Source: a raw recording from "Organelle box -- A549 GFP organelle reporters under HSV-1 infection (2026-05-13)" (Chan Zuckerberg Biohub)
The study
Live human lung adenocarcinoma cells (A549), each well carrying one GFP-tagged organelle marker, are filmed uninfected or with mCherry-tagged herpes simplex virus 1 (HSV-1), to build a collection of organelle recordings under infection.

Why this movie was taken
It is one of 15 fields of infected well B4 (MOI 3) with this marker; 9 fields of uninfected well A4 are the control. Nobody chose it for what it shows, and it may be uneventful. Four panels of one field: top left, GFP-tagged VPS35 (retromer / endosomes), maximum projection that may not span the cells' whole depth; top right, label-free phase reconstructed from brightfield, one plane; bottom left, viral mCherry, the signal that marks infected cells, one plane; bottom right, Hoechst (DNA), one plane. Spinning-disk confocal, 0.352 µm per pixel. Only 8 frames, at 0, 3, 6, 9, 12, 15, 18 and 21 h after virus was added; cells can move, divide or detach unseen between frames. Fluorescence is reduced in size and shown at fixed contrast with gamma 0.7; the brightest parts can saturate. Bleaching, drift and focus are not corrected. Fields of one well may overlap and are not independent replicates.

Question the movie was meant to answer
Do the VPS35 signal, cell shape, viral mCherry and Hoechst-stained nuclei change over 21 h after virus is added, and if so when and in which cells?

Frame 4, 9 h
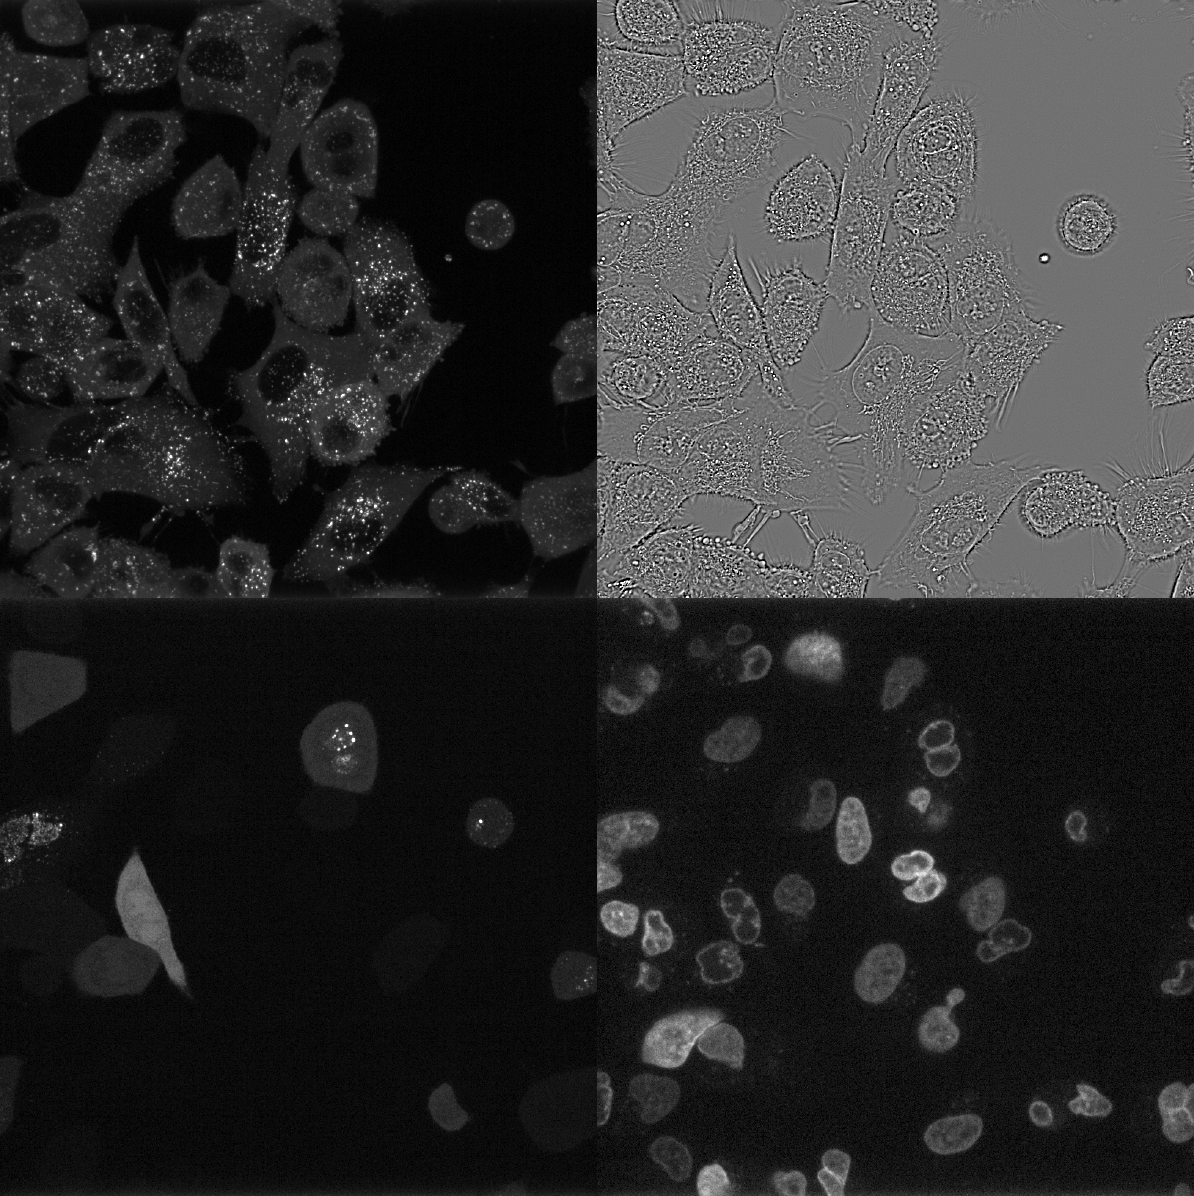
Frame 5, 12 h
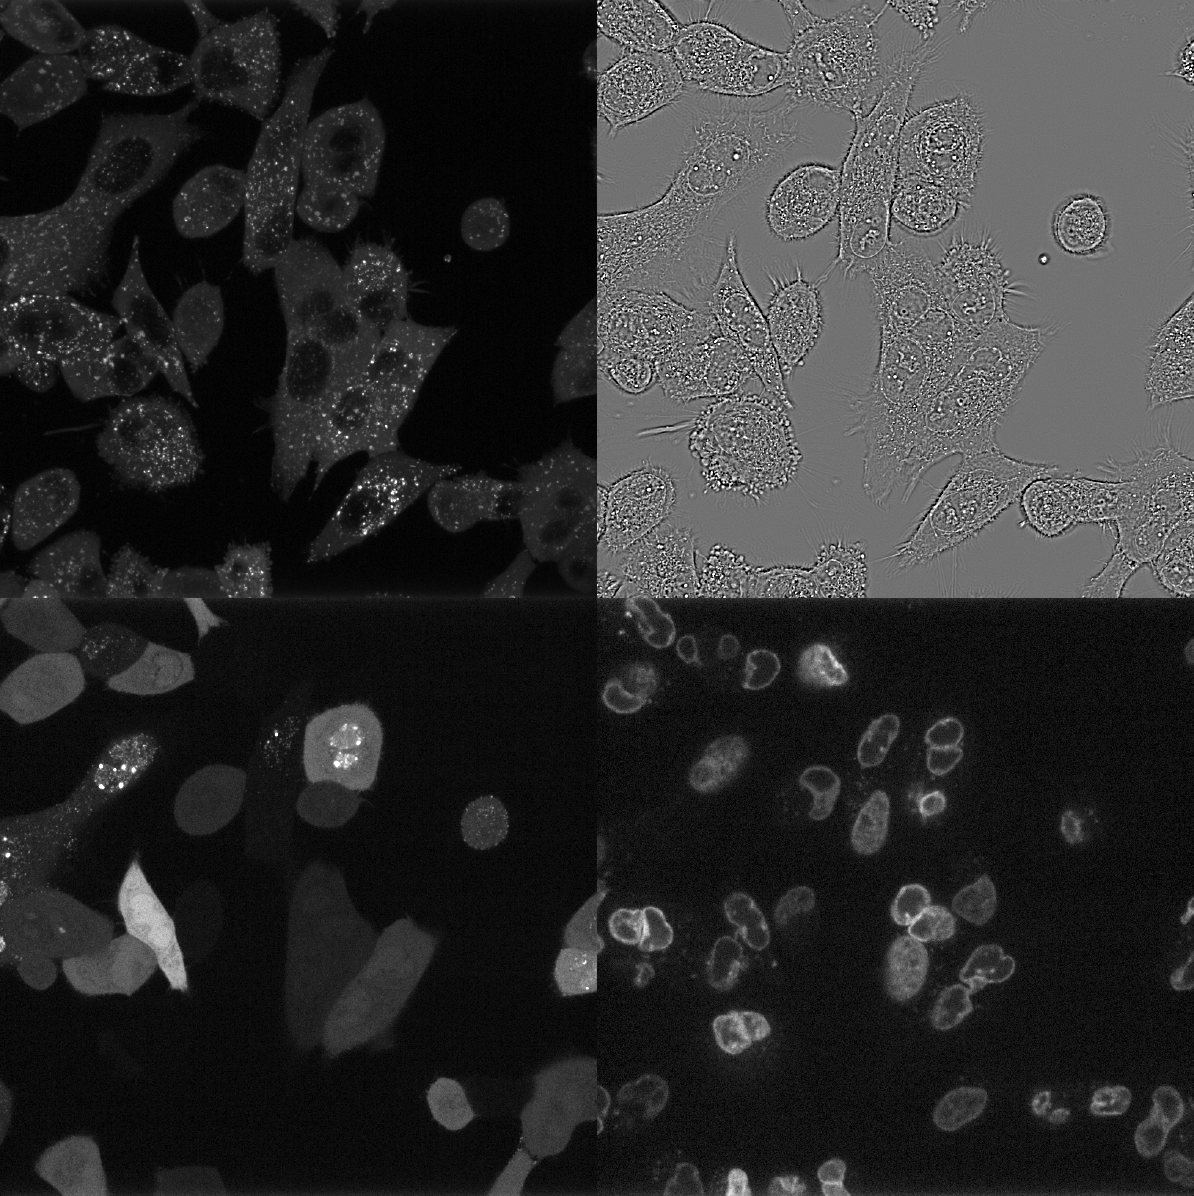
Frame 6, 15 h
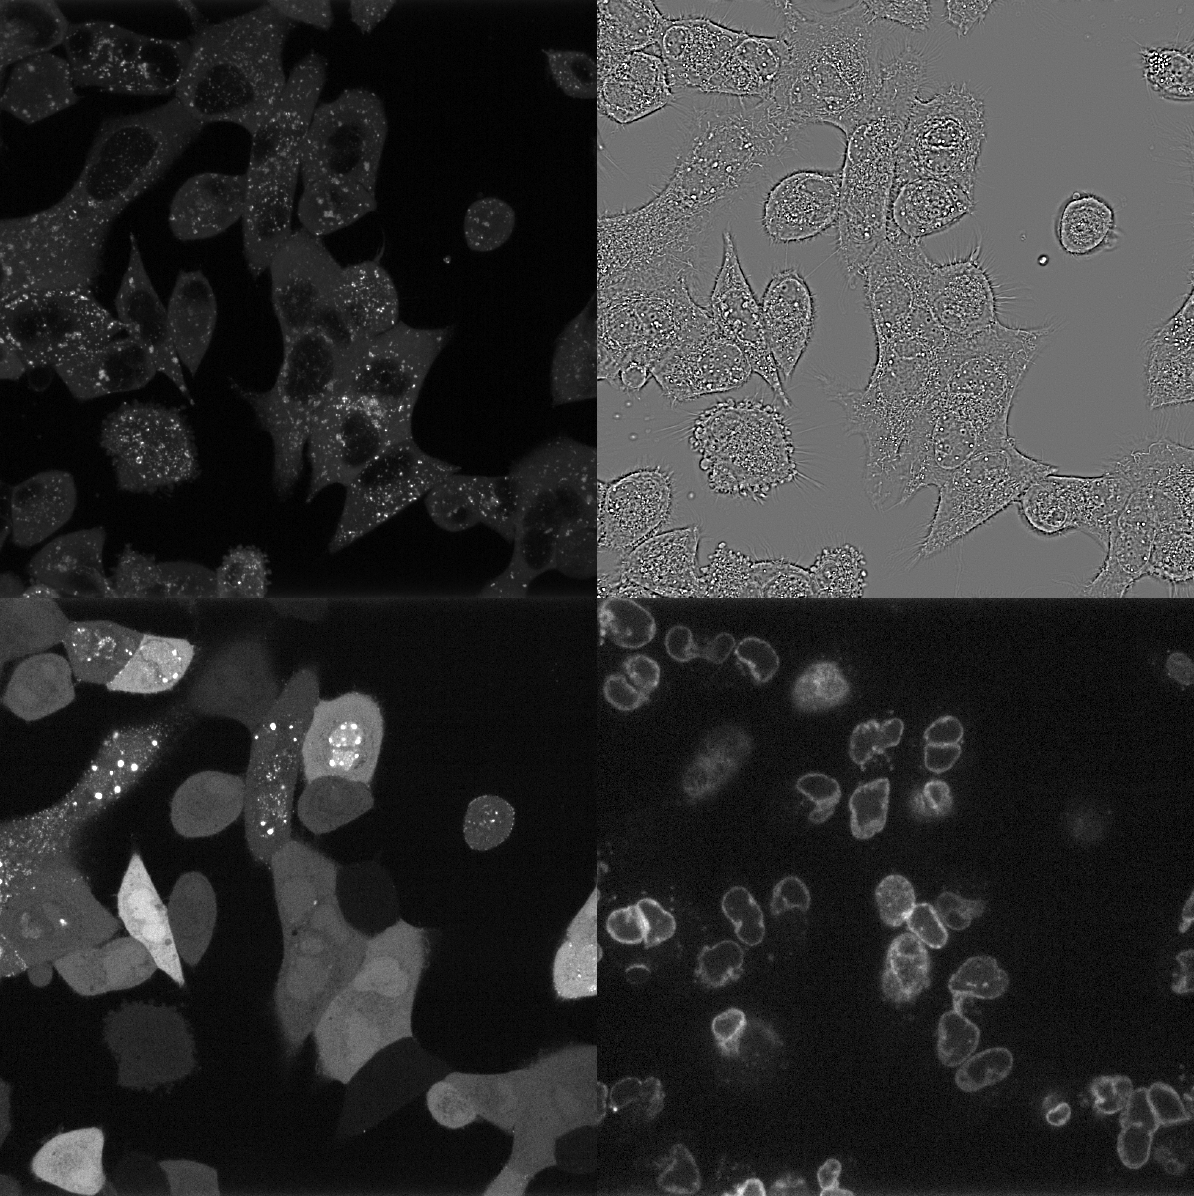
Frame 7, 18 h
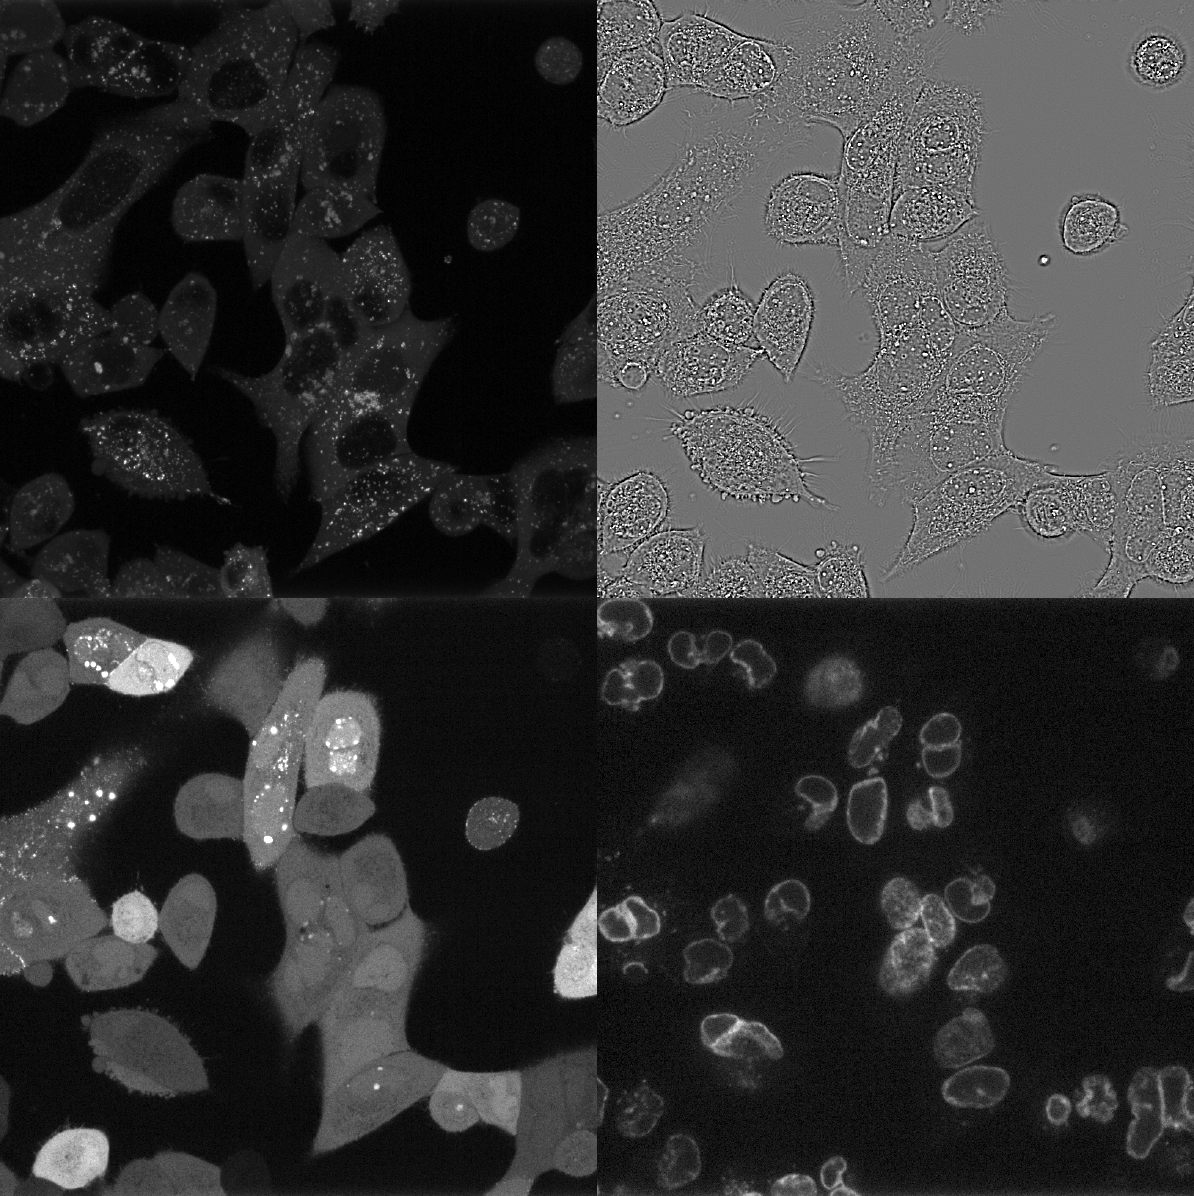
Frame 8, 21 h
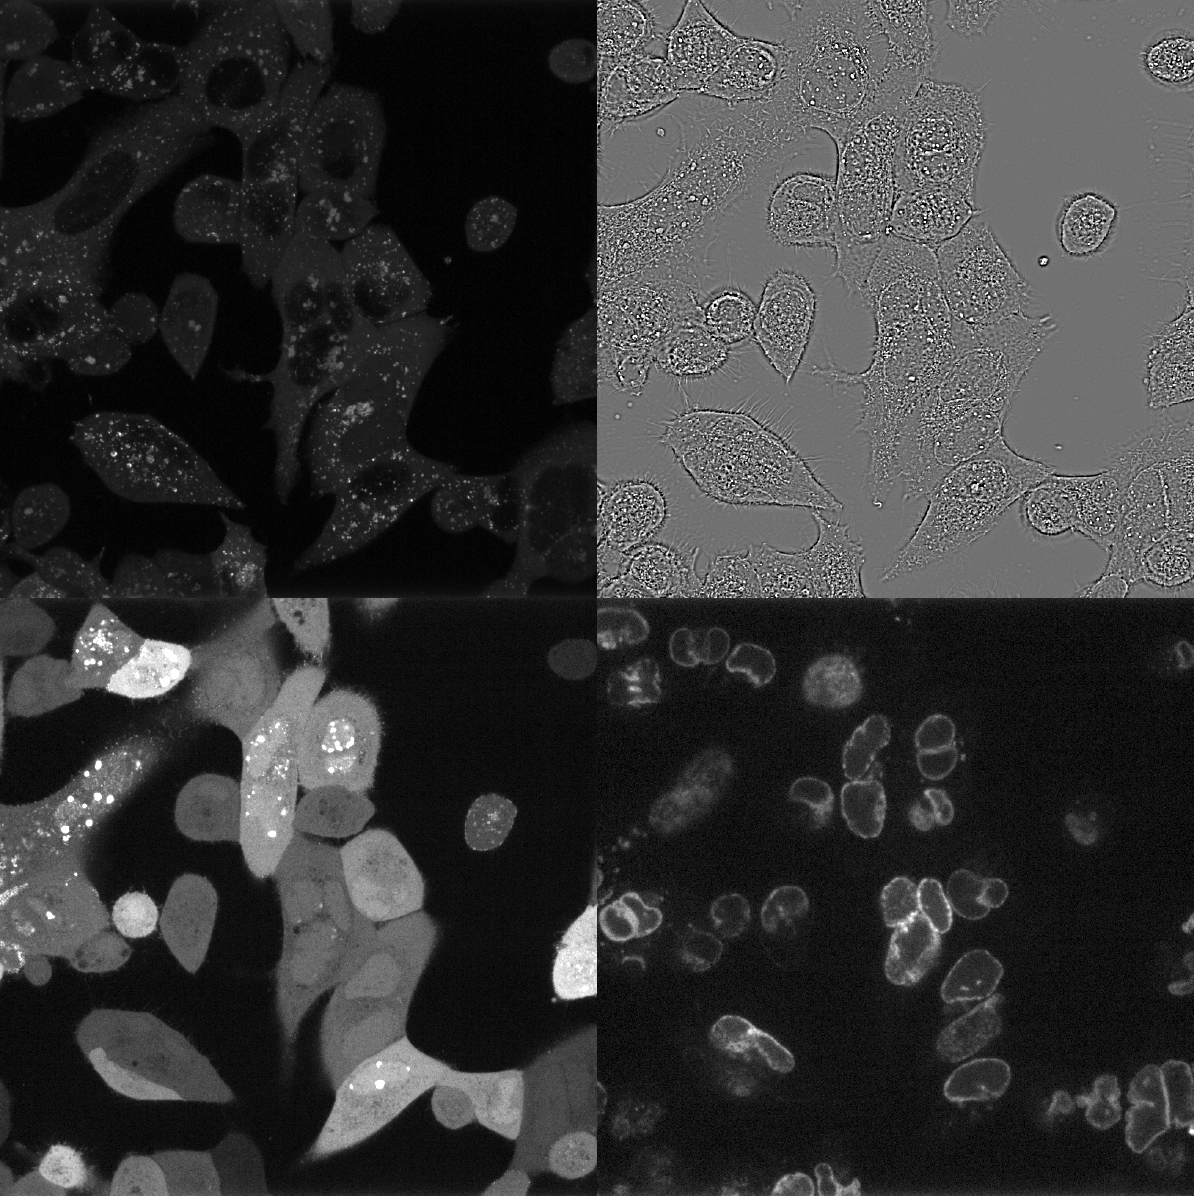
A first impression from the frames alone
Contracted cells spread again as their viral reporter rises. Seen: the mound collapses and blebs at 12 h with a trace of mCherry, then elongates and smooths by 18-21 h as mCherry climbs. The rounded central cell spreads from 15 to 18 h as its mCherry rises about sixfold. Late infection is usually linked to rounding, so recovery during strong expression is unexpected. Inference: there may be an early, transient contraction separate from late rounding, perhaps driven by early signalling or junction loss and later relaxed. Two cases could be coincidence, and the triangular cell does the opposite.

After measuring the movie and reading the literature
Some HSV-infected cells shrink, then partly spread again
In one herpes-infected well, three measured lung-cell bodies that had pulled in partly flattened out again while the viral red reporter rose, but other cells did not, and across the measured cells a rising reporter did not reliably go with spreading.

The link that would make this finding general, respreading aligned to expression onset, was tested only partly and did not come out. Of 27 usable steps with reporter rising at least 1.5-fold, 7 gained and 4 lost more than 10% area; at plateau, 9 of 45 gained and 13 lost (p=0.12, non-independent, filtered). Actin, myosin, ROCK and US3 could not be tested.

What is seen is narrower. Uninfected sheets close their gaps, to 0.95 coverage in 2 of 2 fields, while 4 of 4 infected fields, all one well, fall to about 0.5-0.6. Cells lose contact and show retraction fibres or blebs. In isolated bodies with dim reporter, 8 of 13 steps shrink over 10%; of 6 steps crossing into expression none shrinks and only 1 grows that much.

The two named cases are real. The central cell falls from 7826 px at 9 h to about 3600 at 12-15 h and regains 4911 and 5473 px at 18 and 21 h, as linearised mCherry climbs 25, 196, 393 (hand outlines). The mound is blebbed at 12-18 h, then elongates, growing 25-41% from 15 to 21 h depending on threshold, and its blebs vanish. But the mound is at least two collapsed cells: two formerly separate nuclei, and two sharply bounded mCherry territories at 21 h.

One B4_5 cell goes from 2574 to 3903 px as its reporter appears, although at another threshold its growth starts while the reporter is undetectable. One B4_13 cell looks similar by eye. Against: coverage in B4_5 does not rebound, B4_7 barely does; the triangular cell, a B4_7 cell and a B4_5 cluster contract while expressing; an upper B4_5 cell expresses without measured growth.

Fading lowers late GFP areas, so it cannot explain growth. The projection records widest extent, and single-plane mCherry may vary with cell height, so exact ratios are uncertain. Relaxation after losing neighbours, or loss of cells that never recovered, would look the same at 3 h sampling. Neither named body shows a mitotic figure in any frame.

Contraction followed by respreading is established for vaccinia (PMC5425256). A label-free study saw volume oscillations with vaccinia but not HSV-1 (PMC6249643). HSV-1 pUL7-pUL51 delays rounding (PMC5215335), a plausible but untested reason for staying attached. No paper accompanies the data. I judge it a real change in a few cells, with cause and generality unproven.

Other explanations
1. Ordinary shape fluctuation or relaxation after losing neighbours, coinciding with mCherry because both come late (0.5). For: weak population effect, opposite cells, partial recovery, one cell possibly growing before detectable mCherry. Against: crossing bodies (0 of 6) do not shrink >10% while dim ones do (8 of 13), but n is small, cells recur and time is confounded.
2. Survivorship: cells that do not recover detach unseen (0.15 contributor). Not testable at 3 h sampling.
3. Merging or overlap of cells enlarging a body (0.15, mound only). For: two nuclei and two mCherry territories. Against: sharp mCherry boundary at 21 h; the round cell keeps its own outline.
4. Mitotic rounding and respreading (0.03). A mitotic cell rounds at 3 h in A4_8 and the area is flat at 6 h, but the two named bodies show no mitotic figure in the frames taken.
5. Threshold, fading, projection or focus artefact (0.05). Fading shrinks late GFP area; three thresholds agree in sign for the mound; phase agrees. Size of gain does depend on threshold.

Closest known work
Nearest: PMC5425256 (opened; Durkin 2017): vaccinia makes HeLa cells contract and bleb, maximal about 3 h 40 min, then infected cells respread; F11/RhoC/ROCK. Same sequence; differs in virus, cell, speed and known driver.
PMC6249643 (opened; Yakimovich 2018): label-free live imaging; vaccinia but not HSV-1 or rhinovirus gave cell-volume oscillations; HSV-1 CPE in HeLa from 8-10 h, roughening at 16 h. Volume rather than spread area; no HSV respreading in the passages read. It cites early rounding and late flattening for vaccinia.
PMC5215335 (opened; Albecka 2017): HSV-1 pUL7-pUL51 localises to focal adhesions and delays rounding and detachment; no respreading in the passages read.
PMC10374626 (opened): fixed HSV-1-infected single cells; a later subpopulation is smaller and rounder; no shape tracking in the passages read.
Abstract only: PMC5676043, PMC5850386.
Left as new: possible partial respreading of HSV-1-expressing A549 cells, in a few cells of one well. Only passages and one database were searched.

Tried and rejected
Automatic mCherry watershed tracks merged or split many cells and understated areas near detection; used only after excluding dim starts (<40) and ratios outside 0.6-1.6, a filter that also removes true large changes (for example B4_7 track 15, 0.58). Phase-texture coverage rises late in all infected fields but its contour lies outside cells, so it was not relied on. Phase cross-correlation gave nonsense in early frames; GFP registration used. The lower B4_5 cell depends on threshold (12 h: 2900 px at thr 9, 1974 at thr 11). The upper B4_5 cell turns from ball to polygon by eye without measured growth; not counted as a repeat. 'Mound = single cell' rejected.

